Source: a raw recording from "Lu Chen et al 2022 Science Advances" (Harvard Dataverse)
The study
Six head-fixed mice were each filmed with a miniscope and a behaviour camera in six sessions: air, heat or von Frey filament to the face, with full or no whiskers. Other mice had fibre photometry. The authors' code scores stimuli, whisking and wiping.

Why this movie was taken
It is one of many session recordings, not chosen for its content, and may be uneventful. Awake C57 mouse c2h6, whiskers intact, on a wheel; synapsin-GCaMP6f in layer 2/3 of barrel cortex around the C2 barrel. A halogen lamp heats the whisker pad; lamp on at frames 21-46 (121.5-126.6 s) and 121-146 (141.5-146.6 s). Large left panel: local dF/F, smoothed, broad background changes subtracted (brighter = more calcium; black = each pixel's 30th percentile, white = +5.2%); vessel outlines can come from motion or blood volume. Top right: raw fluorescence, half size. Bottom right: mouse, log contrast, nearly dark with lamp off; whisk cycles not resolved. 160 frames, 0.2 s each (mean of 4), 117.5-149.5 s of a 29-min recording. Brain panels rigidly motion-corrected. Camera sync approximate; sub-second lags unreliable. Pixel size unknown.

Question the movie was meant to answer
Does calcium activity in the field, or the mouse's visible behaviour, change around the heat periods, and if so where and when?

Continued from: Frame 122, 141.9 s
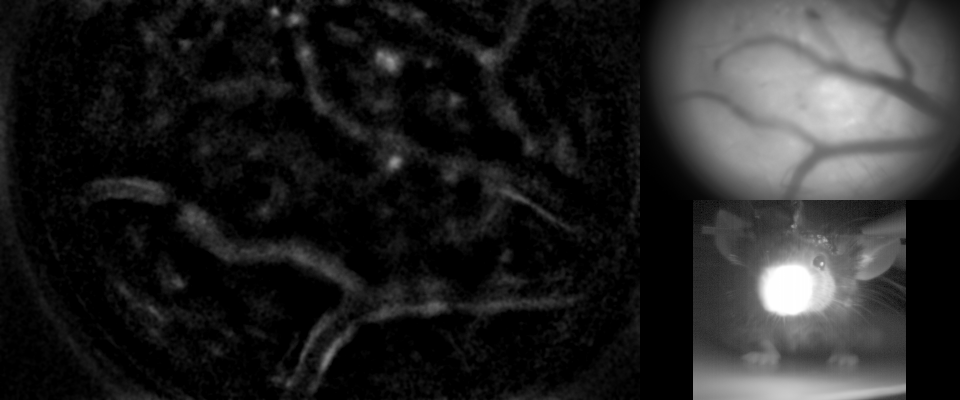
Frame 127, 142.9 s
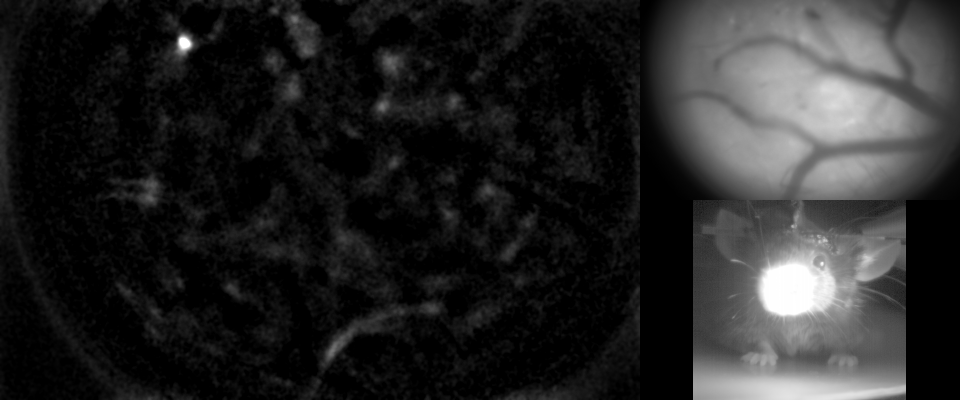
Layer 2/3 grows quieter overall during the first second of heating, although a few individual neurons switch on. Raw fluorescence slips by about 2%, and the cells among the upper vessels and the compact middle cell fade. Against this, a cell near the upper left, barely above background at 141.9 s, is distinct by 142.1 s and near saturation by 142.9 s, as a sustained spike burst would produce. It lies where a cell fired just as strongly at about 132.6 s without the lamp, so it is probably the same neuron and needs no heat to fire. Another, right of the middle, rises from about 142.1 s, peaks near 142.5–142.7 s and starts to fade. A third joins at 142.7 s between the upper vessels. Early skin warming could contribute, but ordinary turnover would look the same.

The vessel bands fade gradually as the lamp stays bright, which further weakens stray light as their cause; refocusing or vessel dilation fits better. The new patch at the lower vessel's left end is therefore ambiguous.

The mouse keeps its forepaws planted, with no wipe, so stepping did not trigger this recruitment. Its whiskers sharpen under steady light because they are held nearly still from about 142.5 s.

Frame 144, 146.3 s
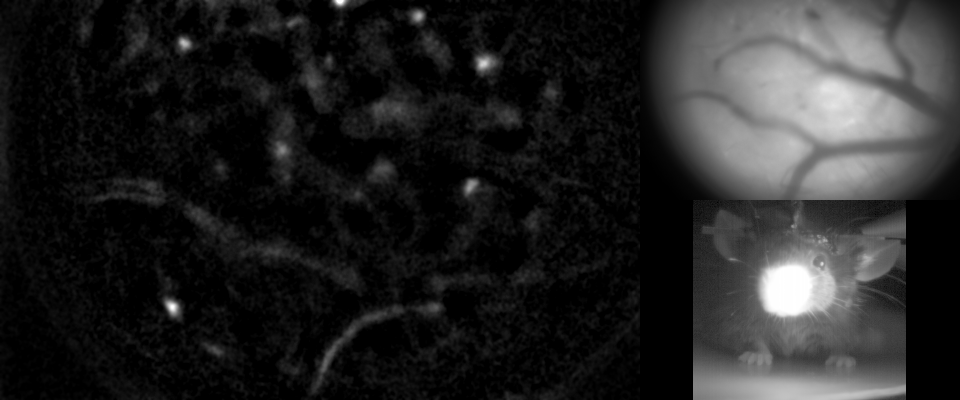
Layer 2/3 recruits neurons one after another through the rest of the heat period, and broad fluorescence now rises with them. A cell below the lower vessel's left end appears by 144.1 s and holds its calcium once bright at 145.1 s. A cell near the upper right vessel starts at about the same time and keeps brightening to 146.1 s, one right of the middle joins by 145.7 s, and top-edge cells are bright by 146.3 s. The long-active upper-left cell dims, probably as its firing slows. Raw fluorescence climbs by about 4–5% across the field from 143.3 to 146.3 s, which dF/F hides, but bright compact spots stay few. These onsets, spread over roughly 2.5–5 s of heating, could reflect accumulating warmth, but ordinary turnover would look similar.

The mouse keeps its forepaws low, shifting only slightly, with no wipe. Its whiskers do move, in brief episodes near 143.3–143.7 and 144.7–145.1 s, and are nearly still by 145.7 s. Whisker movement or arousal could therefore contribute to the broad rise without stepping, and focus change may too.

A curved diffuse band again forms near the middle, peaking around 144.5 s and gone by 145.5 s, while the lower-vessel bands vanish at 143.5 s and then return. Displacement or blood-volume change remains more likely than spreading neuropil activity. By 146.3 s the lamp is starting to dim.

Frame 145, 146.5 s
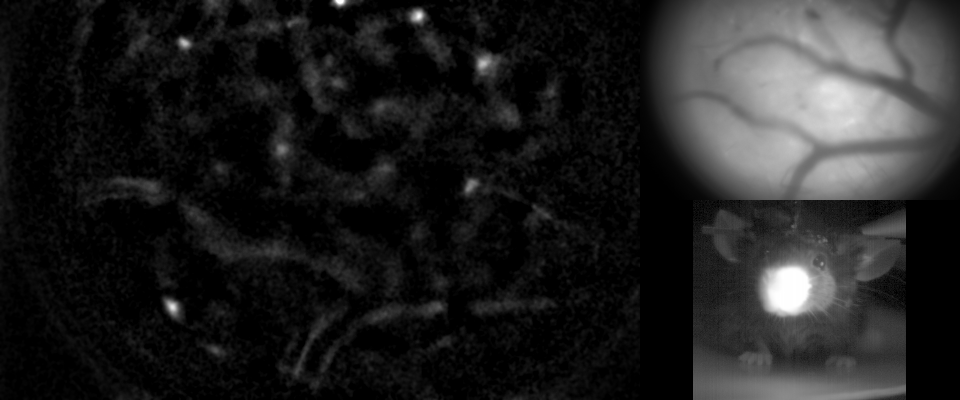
Layer 2/3 shows no distinct response as the second heat period ends, and the active neurons largely stay the same. The cell below the lower vessel's left end keeps its calcium high, and the top-edge cells stay bright. The upper-left, middle and near-upper-right-vessel cells dim only slightly, too little over one frame to say their firing has stopped. Persistence is expected, because warmed skin and GCaMP6f calcium signals both outlast a 0.2 s change in light.

Diffuse patches between the vessel systems weaken while paired bands appear along both sides of the lower vessel's descending trunk, and others extend along its right branch. Because these changes coincide, the fading patches are weak evidence of reduced neuropil activity. Brightening on both sides fits vessel narrowing or refocusing better than simple sideways displacement.

The mouse keeps its forepaws planted and its ears and eye steady, with no wipe. The lamp is now clearly dimming, so its fading whiskers do not show that whisking has stopped.

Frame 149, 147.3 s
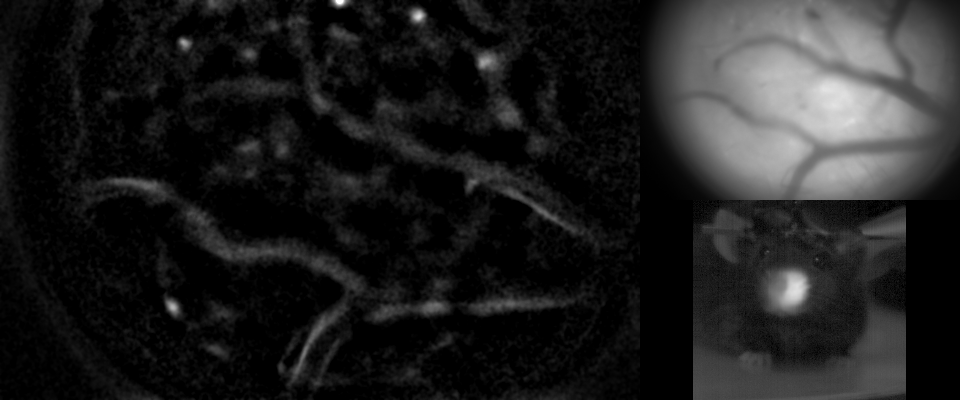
Layer 2/3 shows no shared off-response as the lamp fades; individual neurons diverge as before. The middle cell has lost over a third of its signal since 146.1 s, and the upper-left cell dims slightly, consistent with slowing spiking and calcium clearance. A faint compact spot to the upper-left cell's right strengthens from 146.5 to 146.9 s and persists, probably a modest new recruitment. Top-edge cells stay bright, and the cell below the lower vessel's left end weakens only slightly.

The cell right of the middle, beside the upper right vessel, shrinks into a streak by 146.9 s, just as the upper vessel brightens along its length and the lower one fills in. Focus shift may therefore be hiding it, so its firing need not have stopped. The raw brain image is at its softest near 147.1 s, and the bands strengthen while lamp light falls; both favour a focus change over stray light, and the abruptness makes vessel constriction a smaller contributor.

The mouse's visible forepaw stays planted, with no wipe, so overt stepping is not needed for these changes. Whisking cannot be judged in the fading light.

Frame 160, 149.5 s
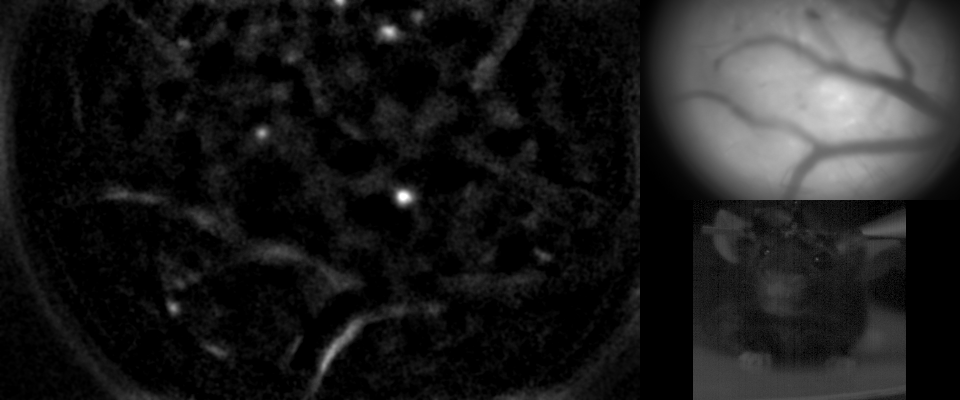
Layer 2/3 recruits a few fresh neurons after the second heat period, again one by one. A cell left of the middle appears by 148.1 s, peaks near 148.5–148.9 s and is fading by 149.5 s, as a brief burst would. One right of the middle climbs from 148.3 s to near saturation at 149.5 s, probably through repeated spiking, and one near the top edge brightens last. Meanwhile the upper-left cell and the one below the lower vessel's left end dim. Residual warmth or arousal could contribute, but similar turnover preceded both lamps.

Raw fluorescence drops by about 5% across the field between 147.3 and 148.3 s. That could be the end of a late, heat-period rise in calcium, but vessel bands vanish and the image sharpens over the same second, so a focus change may explain part of it. The bands then return along the lower vessel with the lamp almost dark, so stray lamp light cannot explain them.

The mouse keeps its forepaws planted, with no wipe. It stepped before, during and after the first heat period but not around the second, so these two trials show neither a consistent movement nor a clear heat-locked cortical response. Sparse, heat-sensitive cells cannot be excluded.

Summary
Lamp heat warms the whisker pad, and trigeminal afferents can relay that warmth through brainstem and thalamus to layer 2/3 of barrel cortex. GCaMP6f reports the resulting spiking indirectly, with a lag. Here layer 2/3 stayed active throughout, with individual neurons handing activity over to others, but its overall level followed the mouse's stepping more than the lamp. Stepping began by 117.9 s, before any heat; from 118.3 s raw fluorescence rose about 7% across the field, and bright cells went from about 8 to 20. Vigorous stepping at 122.5–124.9 s, during the first lamp, brought a further rise. The mouse stood still late in that lamp, stepped again from about 127.0 to 132.8 s, and bright cells were most numerous near 129 s (about 38), after the heat. Once the paws were planted at 133.2 s, activity fell between 134.2 and 136.8 s to its starting level. In the second heat period (141.5–146.6 s) the paws stayed planted and only a few cells were bright at a time. Broad fluorescence first slipped, then rose 4–5% by 146.3 s, and fell after the lamp. Vessel-shaped signals came and went, probably from focus, brain movement, blood volume and subtraction of broad changes.

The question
The movie answers only partly. Calcium activity did change around heat: cells between the vessel systems and beside the lower right vessel joined at 122.7–126.2 s with a field-wide rise, and an upper-left cell, then several others, at 142.1–146.3 s. However, a field-wide rise also came with stepping before the lamp, and comparable single-cell events occurred without heat (118.5–121.3, 132.4–133.8, 137.8 and 148.1–149.5 s); the upper-left cell had fired as strongly at 132.6 s. No shared, consistent response to lamp onset or offset appeared. This fits other recordings in which noxious heat to the whisker pad barely engaged layer 2/3 of the barrel field, unlike the neighbouring dysgranular zone (PMC9243138). Visible behaviour was stepping from 117.9 to 132.8 s, with short pauses, strongest during the first lamp. The second lamp brought only slight shifts and brief whisker movements (143.3–143.7, 144.7–145.1 s). No wipe was seen in either. In four other heat sessions, from this mouse with whiskers trimmed and three others, limb movement clearly rose in six of eight lamp periods, although better lighting may inflate that. Heat may therefore reach this cortex partly through behaviour, and two trials cannot separate the two.

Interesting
1. Layer 2/3 was more active in the first heat period, with stepping, than in the second, with planted paws, and it quietened about a second after stepping ended, not when heat ended. Running is known to raise activity in about a third of layer 2/3 barrel cortex neurons (PMC6565743). That movement or arousal dominates here is likely, with moderate confidence; response adaptation is an alternative. Track wheel speed, pupil and whisking over many trials, with lamp light but no heat as a control.

2. Vessels looked dark in dF/F while tissue was bright (122.7–126.2 s) and bright once tissue had dimmed (135–141.4 s). Subtracting broad changes may create much of this. Running dilates cortical arteries (PMC7556878), so slow constriction afterwards could contribute, while the abrupt episodes at 141.9 and 147.1 s came with a softer image and are probably focus shifts. Low to moderate confidence. Measure vessel diameter in raw images alongside a calcium-independent reference channel.

3. Neighbouring neurons differed in persistence: the close upper pair faded within about 1.5 s after 129.0 s, whereas the pair above the lower vessel stayed bright from 128.0 to about 132 s. These could be different cell types or firing modes, since synapsin labels both excitatory cells and interneurons. The difference in duration is fairly certain; its cause is a guess. Use cell-type-specific GCaMP with two-photon imaging.

